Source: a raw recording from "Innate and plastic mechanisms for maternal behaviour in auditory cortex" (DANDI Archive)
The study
The authors image calcium in excitatory or inhibitory neurons of the auditory cortex of female mice while playing tones, recorded pup distress calls, and calls morphed faster or slower, to ask how much sensitivity to pup calls is innate and how experience with pups and oxytocin shape it.

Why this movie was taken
It is one of many recordings. NV54, a virgin female co-housed with a mother and litter, was tested for retrieval every 12 hours and imaged at several stages; this one is from when she had just begun to retrieve pups. Calls with changed intervals between syllables were played, but sound times are not stored; the session name suggests call 71b, listed as a prototype. In vivo two-photon imaging of a calcium indicator (type not recorded) in excitatory neurons; a cell brightens as calcium rises with firing. One grey panel, 232 frames about 0.26 s apart, 0 to 59.14 s, an excerpt (raw frames 225-458 of 1220). Three-frame running mean (0.8 s), slight smoothing, fixed contrast, gamma 0.7, enlarged 1.5-fold. No motion or bleaching correction, so image shifts or focus drift can alter brightness. Scale not recorded; view may be rotated or mirrored. The clip was not chosen for its content and may be uneventful.

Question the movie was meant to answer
Do excitatory neurons change brightness while tempo-morphed pup calls are played at this stage, and if so which cells and when?

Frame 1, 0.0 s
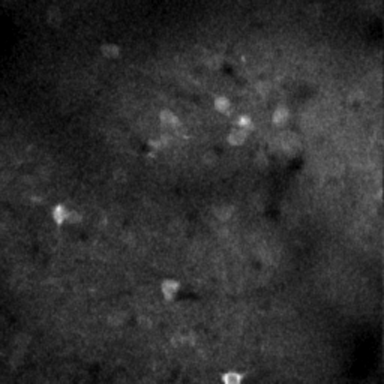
These are excitatory neurons of the auditory cortex, which receive thalamic and neighbouring cortical input under the control of local inhibitory cells. When a neuron fires, calcium enters through voltage-gated channels and its indicator brightens within a fraction of a second, then fades more slowly, so the movie reports bursts better than single spikes. Pup distress calls are trains of syllables with a regular tempo. In other work, auditory cortical responses to played pup calls grow in co-housed virgins up to their first retrieval (PMC8387235), and oxytocin acts on inhibition so that it comes to balance excitation in experienced females (PMC4649022). Here the female has just begun retrieving, and altered syllable intervals test how widely her neurons accept call timing.

At this moment only a sparse set of cell bodies stands out: a loose cluster, a bright cell with a dimmer partner beside it, and a few isolated cells. The one cut off at the edge of the field has a bright rim, a dimmer centre and short processes, probably cytoplasmic indicator around a nucleus. The diffuse glow between them is neuropil, the mesh of dendrites and axons, and the dark branching gaps are probably blood vessels. A single frame cannot separate recent firing from high resting calcium or strong indicator expression, so this serves as the baseline for judging later transients.

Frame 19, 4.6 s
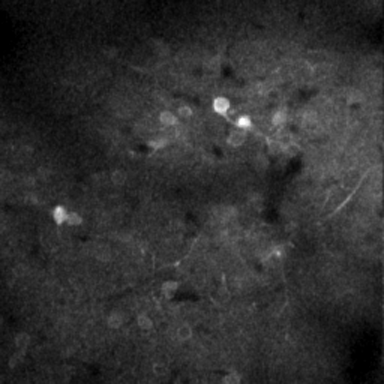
Two neighbouring neurons in the upper cluster have just fired, probably in bursts. Both dimmed over the first 2 to 3 s and stayed low until 3.8 s. The compact lower body then rises from about 4.1 s and the round neuron about 0.4 s later, so by 4.6 s the first is near its limit while the second is still climbing. A thin process between them and its extension past the compact body also lit up, as expected if action potentials carry calcium into dendrites. The two quiet cells flanking the cluster keep nearly constant signal, so a focus shift does not explain it. The close timing suggests shared input or a connection, but without sound times it cannot be called a call response.

The activation is already wider than this pair. By 4.4–4.6 s a small ring-shaped cell left of the round neuron, a bright spot below the central gap and a long neurite near the edge appear with it. Earlier, a cell left of the cluster brightened at 2.3 s and faded by 4.6 s, and aligned neurite segments lit up at 3.1–3.8 s. A brief jolt near 2.5 s dimmed quiet cells by about a quarter, so it may have helped reveal those segments. The edge cell and the isolated tapered cell beside the lower gap faded smoothly while quiet cells held steady, so both were probably clearing calcium from firing before or at the opening frame.

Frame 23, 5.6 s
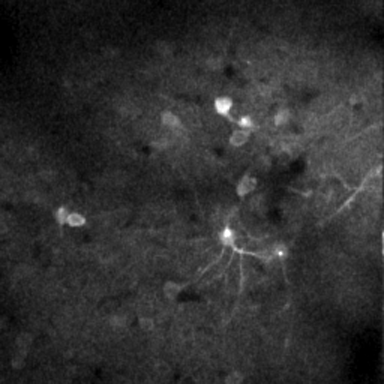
A second neuron now fires a strong burst, spreading the activation beyond the upper pair. The compact neuron below the central gap is almost invisible at 4.6 s and rises more than tenfold by 5.6 s, its radiating dendrites filling with it. Such a joint rise of soma and dendrites is expected when back-propagating action potentials open calcium channels throughout the arbor. A cell body beside the gap starts from about 5.1 s and the left-hand partner brightens as a crisp ring, probably also by calcium entry, with the signal rising first in the cytoplasm around the nucleus. The bright spot below the gap and the branched neurite near the edge were already rising about half a second before the compact neuron, so the spot is probably part of a different cell rather than this neuron's own trunk.

The lower ring-shaped cells soften somewhat, so the plane may move slightly, but the other quiet somata keep nearly all of their signal and the tissue barely shifts sideways. A depth change is therefore a poor explanation for so many large rises. The round neuron peaks near 5.1 s and the compact upper body near 4.9 s, and both stay bright; the small ring-shaped cell beside them fades quickly. Firing is thus passing through several neurons within about 1.5 s, which could reflect shared input, recurrent excitation or a sound, and nothing here separates these.

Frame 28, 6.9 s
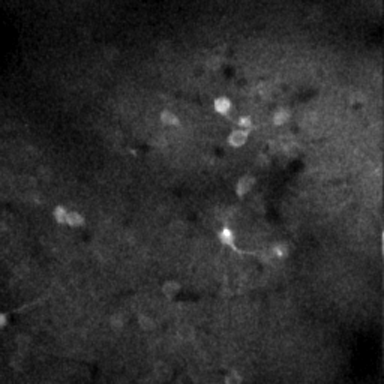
The compact neuron is at the peak of its burst and its thin dendrites are already clearing calcium. Its soma stays near the display limit from 5.9 to 6.4 s and has barely eased by 6.9 s, while the base of its thick process drops to about half by 6.7 s and the fine branches are mostly gone by 6.4 s. Thin dendrites have more membrane per volume and usually extrude calcium faster than somata in other work, and quiet somata hold their signal over this interval, so clearance explains this better than the dendrites leaving the optical section.

The neurons that fired first are also decaying: the round neuron loses about a quarter of its signal and the compact upper body about two fifths between 5.6 and 6.9 s, and the branched neurite near the edge fades out. The left-hand partner loses its crisp rim as its centre catches up, and its bright neighbour keeps fading. Meanwhile the cell below the upper pair begins to rise as a ring, and at 6.4 s a new cell and its process appear at the opposite edge, so recruitment has not quite ended. The small spot softens within a rounded glow, perhaps a process meeting its own soma.

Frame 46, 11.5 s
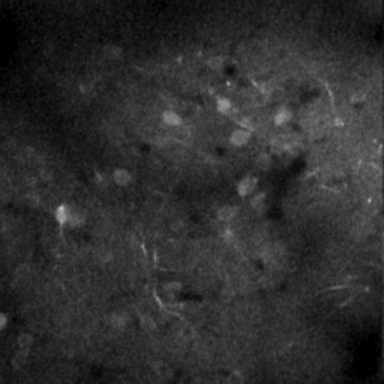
Individual neurons now fire in turn, each fading over seconds. The cell below the upper pair completes its rise by 7.7 s, bright around a dark nucleus, with a dendrite toward its neighbour. The tapered cell beside the lower dark gap brightens between 7.2 and 7.9 s, for the second time since the opening frame. A third cell, faint at 8.4 s, forms a strong ring by 9.2 s, and the cell beside the central gap gives a smaller second rise with it. Rapid calcium entry and slower clearance would produce this, and nearby quiet cells and vessel gaps hold their places.

The compact neuron loses its process by 8.4 s and most of its body signal by 11.5 s, falling with a time constant of about 3 s, as expected for calcium decay after a burst.

From 11.3 s the bright left-hand cell climbs several-fold with its descending process, and scattered neurites appear with it, among them the same aligned segments that lit up at 3.1–3.8 s. The quiet somata keep their signal, so these are probably co-active dendrites or axons, although the tissue shifts sideways slightly then and a contribution from movement cannot be excluded. Without sound times, neither can be tied to a call.

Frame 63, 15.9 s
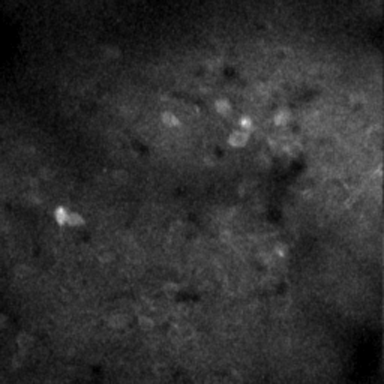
Two neighbouring pairs fire at different times. In the left-hand pair the bright cell, already climbing at 11.5 s, peaks near 13 s; its partner brightens about a second later, threefold between 12.3 and 13.1 s, as a rim whose centre has caught up by 14 s, and then fades slowly. Both are high together, so calcium entry in each fits better than an exchange between depths. In the upper cluster, the lower cell dims until 14.6 s, then forms a bright ring by 15.1–15.4 s. The compact upper body climbs from 14.1 s and is still rising steeply at 15.9 s as that ring eases. The round neuron beside it does not rise, so the compact body has its own activity and is probably a small soma or a thick trunk of another cell.

The spot below the central gap also brightens from about 15.4 s, as it did when the compact body fired at 4–5 s; the repetition hints that they share a drive or belong to the same cell.

The cell beside the central gap continues its slow decline and is almost lost by 15.9 s, consistent with calcium clearance. The scattered neurites fade by 13.8 s while quiet somata stay level, so they too were probably clearing calcium.

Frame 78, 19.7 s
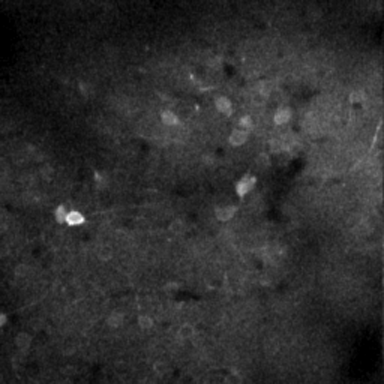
The left-hand partner has probably just fired a strong burst. After fading until about 18.4 s, it rises about fivefold between 18.9 and 19.7 s to its brightest level yet, forming a ring around a dark nucleus, as expected for cytoplasmic indicator. A thin process aligned with it also lights up, probably a dendrite or axon carrying calcium. Its neighbour only continues a slow decline and quiet somata hold level, so calcium entry is the better explanation.

Earlier, the compact upper body completes its rise at 16.6 s and the spot below the central gap peaks with it, near 16.4 s; both then decay together. A neuron beside the central gap, which was last active at 5–9 s, rises about eightfold between 16.6 and 17.9 s and stays bright, as continued firing could produce. Its quick rise from near nothing, with quiet cells unchanged, favours firing over entry into the optical section. A dimmer triangular cell just below it firms up by 17.9 s; that change is small, and isolated neurites appear then too, so it may be partly movement. Without sound times, none of this can be assigned to a call.

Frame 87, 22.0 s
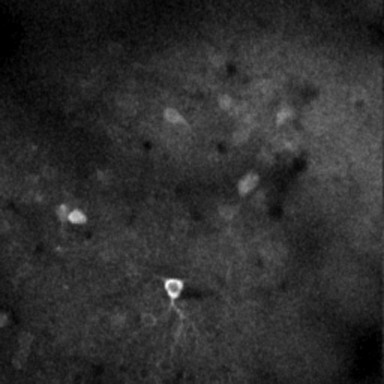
A tapered neuron beside the lower dark gap has just fired a strong burst, the steepest isolated activation so far. It was moderately bright in the opening 2 s and briefly near 8 s, then silent for more than ten seconds. Its soma is indistinguishable from neuropil at 21.2 s, becomes a faint ring at 21.5 s and is among the brightest cells by 22.0 s, still climbing. The tissue slides a little sideways at the time, but the gap and most nearby cells change little, and nothing else rises with it, so calcium entry is the clear explanation. The tapered soma around a dark nucleus is probably pyramidal. Its lower end gives off a dendrite whose branches also light up, as expected if back-propagating action potentials open calcium channels there.

The left-hand partner peaks near 20.2 s and then fades, consistent with calcium clearance. Its dark nucleus fills in by 20.5 s, about a second after its rim began to rise. Signal entering the nucleus behind the cytoplasm would do this without any movement, and the same rim-first sequence was seen in its earlier rises. The two neurons begin to rise about 2 s apart, which argues against one shared burst.

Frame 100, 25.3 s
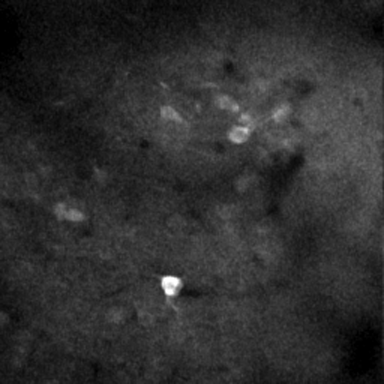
The newly active pyramidal neuron holds its calcium high in the soma while its dendrites clear. Its soma reaches the display limit by 22.8 s; its fine branches fade by about 23.6 s and mostly the proximal stem remains by 24.3 s. Thin dendrites have more membrane per volume and usually extrude calcium faster; continued firing could also sustain the soma. Its dark nucleus fills in from 22.3 s, trailing the rim by about half a second, as in the left-hand partner, so signal reaching the nucleus late is likelier than a depth change.

A second activation begins in the upper cluster. A small bright spot beside the round neuron, separate from the compact body, flares by 24.3 s and may be a dendrite cut across. The lower cell appears then as a faint ring, which brightens strongly by 24.8 s with a process extending toward the right-hand neighbour, and the compact body rises modestly with it while the small spot fades. The neighbour itself does not brighten, so shared activation of that cell is not shown. Surroundings were stable until then, which favours calcium entry.

The cell beside the central gap and the bright left-hand cell decline gradually, consistent with clearance. At 25.3 s the tissue jumps sideways by about a quarter of a soma width and new neurites appear, so those may reflect movement.

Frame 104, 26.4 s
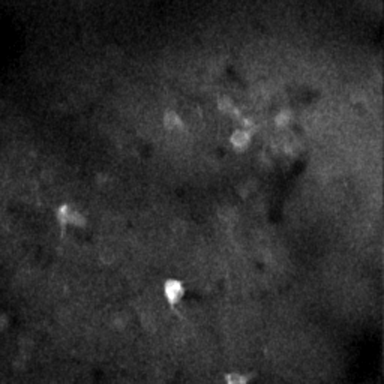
Two widely separated neurons begin to brighten together, just as the tissue makes its largest sideways jolt so far. From 25.9 s the edge cell returns as a ring with short processes and grows severalfold by 26.4 s, although the tissue drifts toward that edge, which should push it out of view. Over the same half second the bright left-hand cell doubles, with a bright cap and its descending process. Both were also bright at the opening frames. Quiet somata are dimmed by the jolt rather than brightened, so renewed firing in both is plausible, but a depth change during the jolt could contribute and this interval alone does not settle it. Neurites near the upper cluster fade as the central vessel gap sharpens, which is more likely movement.

The pyramidal neuron stays intensely bright more than 4 s after its rise, so its calcium remains high through slow clearance or further spikes; its rounder outline fits the displacement. The upper ring-shaped cell dims only modestly. Its connecting process fades without a rise in the right-hand neighbour's soma, so it is no evidence of transmission between them.

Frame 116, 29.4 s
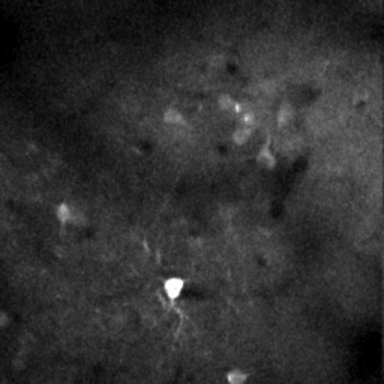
The pyramidal neuron still holds very high calcium about 7 s after its rise. Other neurons here have lost most of their signal within 2 to 4 s of their peaks, so it probably keeps spiking. Its lower dendrite is visible until 27.4 s, vanishes by 27.9 s, then returns from 28.9 s with more branches by 29.4 s. Renewed spikes invading the dendrites could do this, but the tissue is displaced again near 29 s, quiet somata dim and the soma changes outline, so movement probably contributes. The earlier fading of these branches is therefore weaker evidence for fast dendritic clearance than I suggested.

Other neurons complete bursts meanwhile. The bright left-hand cell peaks at 27.1–27.4 s and falls to half by 29.2 s, and the edge cell climbs to a plateau by 27.6 s and then eases. In the upper cluster the compact body peaks at 27.9 s and decays, the small spot beside the round neuron flares by 26.9 s, and the ring-shaped cell holds until 27.4 s before dimming. Their overlap does not establish sequential firing.

Beside the central gap, a tapered cell emerges at 27.9 s and gains a clear ascending process by 28.9 s, probably an apical dendrite. Its appearance follows the tissue displacement, so calcium entry is uncertain.

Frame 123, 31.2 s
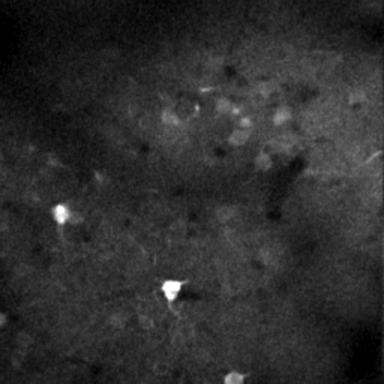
The bright left-hand neuron is firing again. Its soma climbs from 29.2 s, slowly at first, then steeply between 30.7 and 31.2 s to its brightest level so far, nearly threefold in all, while its descending process stays visible. Quiet somata are merely recovering from the displacement near 29 s and change by less than a third, so refocusing can account for only part of the rise. The edge cell dips and then rises again over the same second, as it did when this neuron fired near 26 s, which hints that the two receive common input.

The tissue resettles during this interval and exchanges which parts of the pyramidal neuron are seen. Its lower branches and the neurites above it fade after about 30 s, while another dendrite extends from the soma's broad upper corner, and the soma stays at the display limit. Falling calcium would not exchange one dendrite for another. Beside the central gap, the tapered cell dims, loses its ascending process and rounds off, as unconnected neurites appear in the upper cluster and at the opposite edge. Calcium in the pyramidal soma remains high, but a saturated signal does not show whether it is still spiking.

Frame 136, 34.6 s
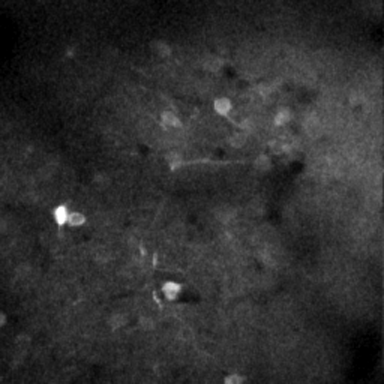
The pyramidal neuron has probably stopped or slowed its firing, so its calcium is finally being cleared about 11 s after its rise. Its lower dendrite is lost by 32.8 s, and the soma falls steadily from the display limit to about half by 34.6 s while its broad-shouldered outline largely persists. Meanwhile the bright left-hand neuron stays near that limit throughout as other structures come and go, so its calcium is genuinely high.

Two other neurons now brighten. In the upper cluster, the round neuron more than doubles between 33.8 and 34.6 s, with its dendrite angled toward its lower neighbour. The left-hand partner becomes a sharp ring only between 34.1 and 34.6 s, without its neighbour dimming in exchange. Firing is probable in both, the rim-first appearance of the partner matching its earlier bursts. A long process below the cluster and the aligned neurite segments near the pyramidal neuron appear at the same time. Those segments have lit up together before, at 3–4, 11.5 and 29.5 s, and they probably belong to one cell that is active again. A small movement near 33 s precedes all this, but quiet somata change far too little to produce it.

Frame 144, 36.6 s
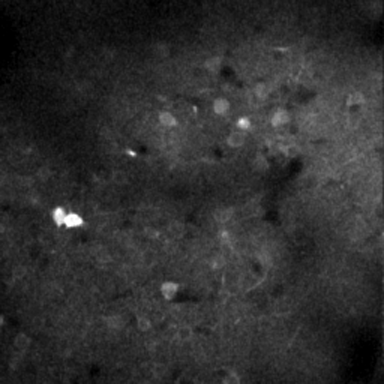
The left-hand partner is firing a sustained burst, its strongest signal so far. Its ring brightens steadily from 34.6 s, and by 36.4 s its dark nucleus has filled in and the soma is near the display limit, the same rim-then-centre sequence as in its earlier bursts. A thin process pointing away from its neighbour appears by 35.8 s, probably a dendrite or axon. The neighbour stays bright until 35.8 s and then only eases, consistent with clearance.

In the upper cluster, the compact body rises sharply between 34.6 and 35.3 s where the round neuron's process had ended, peaks near 35.6 s and begins to decay as the round neuron fades. It has fired on its own before, so it is probably a separate cell. The small ring-shaped cell left of the round neuron flashes with it near 35.3 s. From about 35.6 s the compact neuron below the central gap rises weakly, peaking at 36.1 s as its dendrites fan out again. The same order, compact body and ring first and compact neuron about a second later, was seen at 4–6 s, so a common drive is possible, though two cases prove little. The long process below the cluster and the neurites near the pyramidal neuron fade. The pyramidal soma keeps its shape while dimming, consistent with continued calcium clearance.

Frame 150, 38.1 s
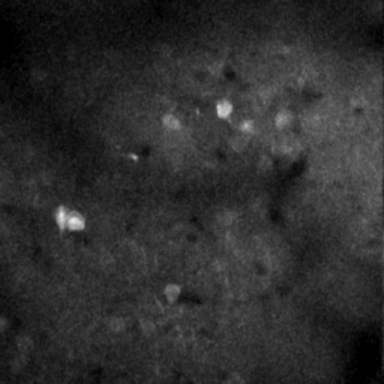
The round neuron in the upper cluster has probably just fired a new burst. It is still a modest, filled disc at 36.9 s, then becomes a bright ring by 37.1 s and reaches about double its signal by 37.4–37.6 s, as expected when calcium rises first in cytoplasm around a more slowly responding nucleus, whose centre has filled by 37.9 s. Its process lights up along the line to the compact body, probably a dendrite. Most neighbouring somata stay level through this rise, favouring calcium entry over a depth change. The compact body dims instead of rising with it, so it is more likely a separate soma than this neuron's own dendritic trunk, and the contact does not show transmission.

From about 37.6 s the tissue drifts sideways and the ring-shaped lower cells soften, so the plane is probably moving briefly. The compact neuron below the central gap and its fine branches fade over the same time, consistent with calcium clearance after its weak rise. Both left-hand neurons dim together and change outline, and one regains its descending process. Their fall therefore mixes movement with possible calcium clearance. The pyramidal soma stays dim, with no sign of renewed firing.

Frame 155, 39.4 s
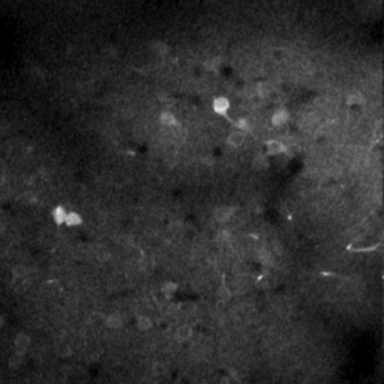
The tissue jolts near 38.4 s and has resettled by 39.2 s, and the view now shows more of how the round upper neuron is built. Its soma stays bright, eases slightly and begins to climb again at 39.4 s, while its process sharpens from 38.7 s into a tapering stalk. By 39.4 s this stalk reaches the compact body and a fainter line continues beyond it toward a cell by the central gap. It is probably a dendrite passing alongside the compact body, which supports the two being separate, although its high calcium from the recent burst also makes it easier to see.

A curved neurite near the edge emerges at 38.4 s, and several isolated segments follow by 38.9 s, during the movement. At 39.4 s, however, quiet somata are back at their usual strength and the curved neurite remains, so calcium entry in it is at least as likely as a new depth. The cell by the gap gains a crisp ring only between 39.2 and 39.4 s, so firing there is possible but unproven. The left-hand partner shrinks to a filled profile yet stays bright. The pyramidal soma keeps fading toward neuropil, mainly by clearance.

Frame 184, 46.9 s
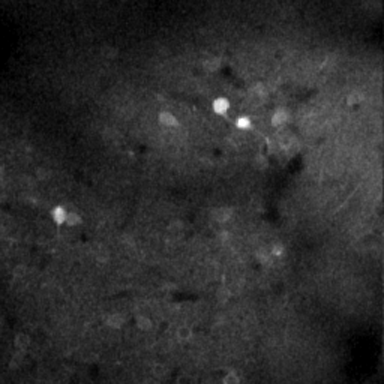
Several neurons fire in sequence here. The round neuron peaks at 39.9 s and the left-hand partner has a small rise by 40.5 s. After a brief jolt near 42 s, in which quiet lower cells dim by about a quarter and the pyramidal soma faintly re-emerges, two separate neurons fire strongly. The bright left-hand cell doubles between 42.2 and 43.0 s with its descending process, and the round neuron rises to the display limit between 42.8 and 43.3 s, its nucleus filling within half a second. Refocusing cannot produce rises this large, because quiet somata only return to normal. The edge cell gives a short rise at 44.5–45.1 s. The partner keeps fading, consistent with clearance, as its neighbour stays bright to 45.3 s and then dims.

The compact upper body is lost from view by 43.0–44.3 s, starts to rise at 44.8 s and is near the display limit at 46.9 s, when a thin process on its far side bends down by the central gap. At 44.3 s the round neuron's dendrite curves through the spot where the compact body had been, supporting separate cells; the faint line I extended from that dendrite at 39.4 s may belong to the compact body instead. The spot below the gap, the long edge neurite and the small ring-shaped cell light up with the compact body. The spot and neurite also accompanied it at 4–5 and 16 s, so they are probably a co-active group, or parts of one cell, rather than structures exposed by movement.

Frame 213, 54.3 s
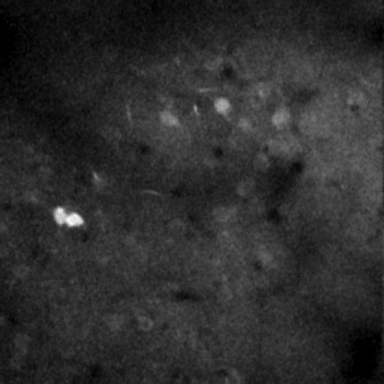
The two left-hand neurons fire strong bursts in turn, and both now carry high calcium. The partner goes first: dim at 47.6 s, it is a bright ring around a dark nucleus by 48.1–48.4 s and a filled profile near the display limit by 49.2 s, with signal reaching the centre after the rim. Its neighbour eases only slightly meanwhile, then rises between 49.2 and 50.2 s along with its descending process, while the partner stays bright. A simple exchange between depths cannot explain both being high. The lag of about 1.5 s could reflect shared input or a connection, but does not establish either. The partner then decays and rises again twice, more weakly, by 53.0 and 54.3 s, probably further spikes, although a small movement near 54 s may add to the last.

In the upper cluster, the compact body holds its plateau to about 48.6 s, falls steeply between 49.4 and 50.7 s and is faint by 54.3 s, while the round neuron declines gradually, consistent with clearance after their bursts. The slower decay of the round neuron suggests continued occasional spikes. A ring-shaped cell appears briefly at 49.4 s. Scattered neurites emerge together at 54.3 s as the neighbour loses its process and quiet cells dim slightly, so movement is a likely contributor.

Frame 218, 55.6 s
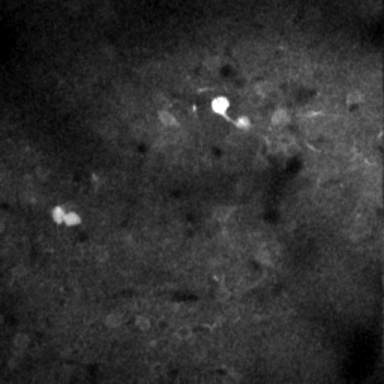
The round upper neuron has probably fired another strong burst. Its soma changes little until 54.8 s, then climbs at each step to the display limit by 55.6 s, passing through a bright-rimmed stage at 55.3 s as expected when calcium rises first in the cytoplasm. Its dendrite lights up from soma to compact body over the same period. Most quiet somata stay level, so a focus change cannot explain so large a rise.

The compact body also fires, from about 55.0 s. The two cells rose within half a second of each other at 4–5 s too, yet the compact body has fired alone at 16 and 28 s and dimmed as the round neuron rose at 37–38 s. They are therefore separate cells that are sometimes recruited together, as shared input would produce. The three-frame averaging blurs so short a lag, so which led is uncertain.

Isolated neurites emerge beyond the central gap and in the lower field by 55.6 s. With the tissue nearly still, they are more likely co-active than newly in plane, which makes this one of the widest activations of the movie, second only to that at 4–5.5 s. Both left-hand neurons ease, consistent with clearance.

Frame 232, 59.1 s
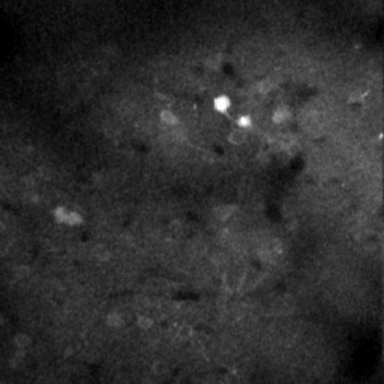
The round upper neuron still carries very high calcium several seconds after its burst. Its soma sits at the display limit to 56.1 s, eases by about a tenth and then holds level to 59.1 s, while its dendrite thins and largely fades. At 5–9 s the same cell had lost about half its signal over such an interval, so it is probably still spiking now, although saturation hides part of the time course. The compact body dips by about a fifth at 57.1 s and then regains its signal, and the spot below the central gap rises with it from about 57.6 s, as at 16 and 45 s. This again suggests a common drive, or one cell, rather than refocusing. Both left-hand neurons dim steadily, consistent with clearance after their bursts.

The neurites beyond the central gap and in the lower field are mostly lost by 56.8 s, when the tissue shifts sideways, so clearance and movement are mixed. From 57.9 s a thin ring-shaped cell emerges below the compact body while fine branches appear near the lower gap; these changes are small and either cause could produce them.

Across the movie, a limited set of excitatory neurons fires repeatedly, sometimes in overlapping groups, while other visible cells stay level. Without sound times, this cannot show tuning to call tempo.

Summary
Excitatory auditory cortical neurons combine thalamic and local input under inhibitory control. Firing admits calcium, which the indicator reports quickly but loses slowly. Here a limited set of neurons fired repeatedly in large bursts that mostly decayed over 2 to 4 s. The round upper neuron rose near 4.5, 37, 40, 43 and 55 s, and the compact upper body near 4, 16, 27, 35, 45 and 55 s; both are bright at 59.1 s. A compact neuron below the central gap fired strongly with its dendrites at 5–6 s and weakly near 36 s. The left-hand partner rose near 12.5, 19.5, 34.5–36 and 48–49 s, and its bright neighbour near 11.5, 26, 31, 42.5 and 49.5 s. A pyramidal neuron by the lower gap was moderately bright for the first 2 s, rose again at 21.5–22.8 s with its dendrites, stayed at the display limit for about 10 s, then decayed with a time constant near 3 s. Activity clustered, most widely at 4–5.5 and 55 s. Several quiet somata stayed nearly constant throughout. The tissue moved by no more than about a quarter of a soma width, mainly at 22–31 s, so movement affects small changes and thin neurites but not the large bursts.

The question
The movie answers this partly. Some excitatory neurons do change brightness, at the times above, while cells a few soma widths away do not. The steepest rises, at 4–5.6, 21.5–22.0, 42.8–43.3 and 54.8–55.6 s, occur while quiet cells stay fairly level, which supports firing. Whether calls caused any of this is not answered. Sound times are missing, the clusters of activity show no regular interval, and the clip has no silent period or other tempo for comparison. In another recording from this mouse at the same stage, also without sound times, most of the same neurons burst again at other times, and one cell that stays quiet here fires once.

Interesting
Some cells repeatedly rise together. The compact upper body and a spot below the central gap brightened jointly at 4–5, 16, 45 and again near 58 s, more closely than in any time-shifted comparison, and the spot's single burst in the second recording coincided with the compact body's largest. The compact body also fires without it. A shared input, a loose assembly or parts of one cell could explain this. Confidence is moderate for the co-activity, low for its cause. Volume imaging with known sound times, then paired recordings, would test it.

Bursts brighten the cell rim first, and the nucleus fills in 0.5 to 1.5 s later, in nearly every rise of the left-hand partner and also in the round and pyramidal neurons. The repetition argues against chance depth shifts. In cultured hippocampal neurons calcium crosses into the nucleus without measurable delay (PMC1950097), so the lag may reflect slower indicator kinetics or buffering in the nucleus rather than calcium itself; light from cytoplasm above and below the nucleus could add to it. A nucleus-targeted indicator would distinguish these.

The pyramidal neuron keeps its calcium high for about 10 s, although it clears with a time constant near 3 s once it starts to fall. Persistent firing or repeated drive is therefore likelier than slow clearance, though saturation hides the plateau's shape. Targeted electrical recording during imaging would settle it.

